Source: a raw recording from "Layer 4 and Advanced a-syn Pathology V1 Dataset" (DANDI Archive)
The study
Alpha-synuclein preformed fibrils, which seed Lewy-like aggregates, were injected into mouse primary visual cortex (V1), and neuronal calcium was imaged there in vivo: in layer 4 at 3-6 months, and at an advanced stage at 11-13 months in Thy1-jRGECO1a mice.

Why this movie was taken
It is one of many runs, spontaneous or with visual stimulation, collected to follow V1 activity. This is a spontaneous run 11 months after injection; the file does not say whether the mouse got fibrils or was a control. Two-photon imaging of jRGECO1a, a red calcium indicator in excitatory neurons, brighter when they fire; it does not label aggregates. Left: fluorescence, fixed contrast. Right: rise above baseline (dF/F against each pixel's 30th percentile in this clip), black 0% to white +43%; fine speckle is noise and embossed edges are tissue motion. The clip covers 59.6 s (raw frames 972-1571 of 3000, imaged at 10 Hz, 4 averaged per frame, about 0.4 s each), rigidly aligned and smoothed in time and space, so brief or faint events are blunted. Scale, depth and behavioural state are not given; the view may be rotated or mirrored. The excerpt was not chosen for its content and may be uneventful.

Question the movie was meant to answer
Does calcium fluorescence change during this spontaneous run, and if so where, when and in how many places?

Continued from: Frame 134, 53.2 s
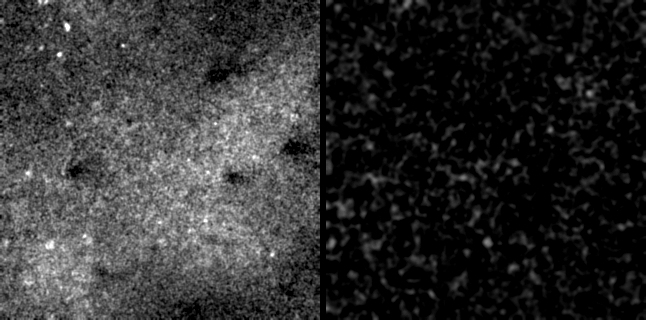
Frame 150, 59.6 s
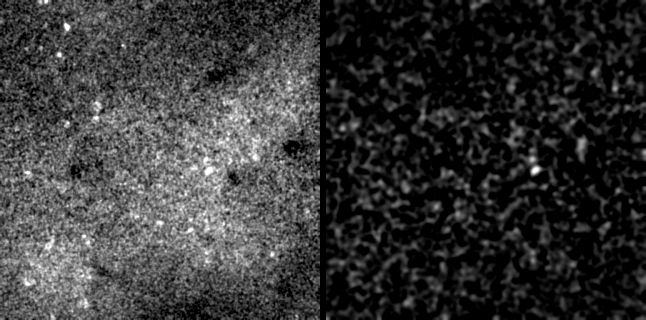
The excitatory network ends the clip as it has mostly behaved: brief, scattered bursts, with weak shared activity between lulls. The bright lower-left structure flares at 53.6–54.8 s, and by 55.2 s most of its dF/F rise is gone although it remains visible in raw fluorescence, so calcium extrusion explains this loss better than defocus. A structure between the left-hand and central gaps is then active at 55.2 s, at a position that brightened near 35 s and well apart from the soma seen near 28 s. Another lower-left structure, raised near 27 s, follows it and peaks at about 39% at 55.6 s. A diffuse rise and sharper lower-left rings accompany them, and the tissue drifts at 54.4–55.2 s, so refocusing may contribute. The field is at its lowest by 56.8 s.

At 58.4 s two separated structures brighten, in raw fluorescence too, with a diffuse patch near the right-hand gap; shared input is possible. The lower cell of the pair above the left-hand gap fires again at 58.8 s, reaching about 40%. All three have faded by 59.6 s. A site above and to the left of the central gap, the one active near 39 s, is bright at 59.2–59.6 s against a low background; its decay goes unseen.

Over the minute, calcium very probably rises at many small sites, some repeatedly, while weak shared rises come and go. Depth drift and noise still prevent an exact count.

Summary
Excitatory V1 neurons brighten when spikes admit calcium, then dim as pumps and exchangers remove it. Without a visual stimulus, these cells fired mostly in brief, scattered bursts lasting about one to two seconds, over a neuropil signal that rose and fell weakly across much of the field. The network began near baseline. Shared neuropil signal was strongest at 10.8 s (about +6%), with further peaks near 17.6, 22.8, 27.2 and 30.0 s, and was weaker afterwards (35.2, 38.8 and 40.8 s). The clearest early burst came from the lower cell of the pair above the left-hand gap, at 14.8–16.0 s. Two structures near the central and right-hand gaps rose together at 16.8–18.0 s, and scattered clusters followed at 21.6–23.2 s and 26.8–27.6 s. Later local bursts came below the central gap (30.4–30.8 s), between the left-hand and central gaps (35.2–36.0 s), at the lower right (38.8–39.2 s, about 57%), above the right-hand gap (45.2–46.0 s) and at the lower left (53.6–56.0 s). A site above and to the left of the central gap was bright at the end.

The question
Yes. Calcium fluorescence very probably changes, locally and at different times. At least 18 small sites brighten clearly for two or more successive frames, and more than 30 do so at a looser limit. No site dims by a comparable amount below its usual level, which noise or movement in and out of focus should sometimes produce. At least four sites, perhaps eight or more, brighten repeatedly. They lie around the left-hand, central, right-hand and upper gaps, and in the lower-left and lower-right tissue. Good examples are the cell at 14.8–16.0 s, the lower-right soma at 27.2 and 38.8 s, and the soma at 45.6 s, whose dim ring remained at 46.8 s. The weak field-wide rises are also probably neuropil calcium, because they did not follow the small drifts in tissue position over the clip. Blood-flow effects were not tested. Noise, averaging and some depth drift prevent an exact count. Nothing here indicates fibril effects.

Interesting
1. One site on the rim of the central gap was probably active repeatedly (7–9, 12, 21 and 42.4 s), and a separate site just above and left of it at 39.2–39.6 and 59.2–59.6 s. They could be unusually excitable neurons or dendrites receiving recurring input. Fairly sure they are two places, less of their identity. Test: motion-corrected traces over all 3000 frames, with a structural marker and volumetric imaging.

2. Weak field-wide rises recurred every few seconds and were larger in the first half. At 27.2 s one peaked with several local bursts while fine structures stayed in place. Spontaneous neuropil signals elsewhere follow cortical electrical activity, and in V1 they are coherent over at least 200 µm (PMC5519560), so shared input is likely. Fairly sure that drift is not the main cause; arousal and blood flow remain open. Test: record running and pupil size, and image a calcium-insensitive fluorophore simultaneously.

3. Adjacent structures above the left-hand gap were active at different times: the lower at 14.8–16, 22.4, 32–34.4 and 58.8 s, the upper more weakly at 23.2, 26.8–27.6 and 35.2 s. At 34.0 s the lower was raised by about 31% while the upper was slightly below baseline. Neighbouring neurons may receive different inputs. A shared dip near 13 s shows that movement affects both. Moderately sure of the difference, unsure why. Test: follow both across runs with visual stimulation, then match them to post-mortem staining for phosphorylated alpha-synuclein.

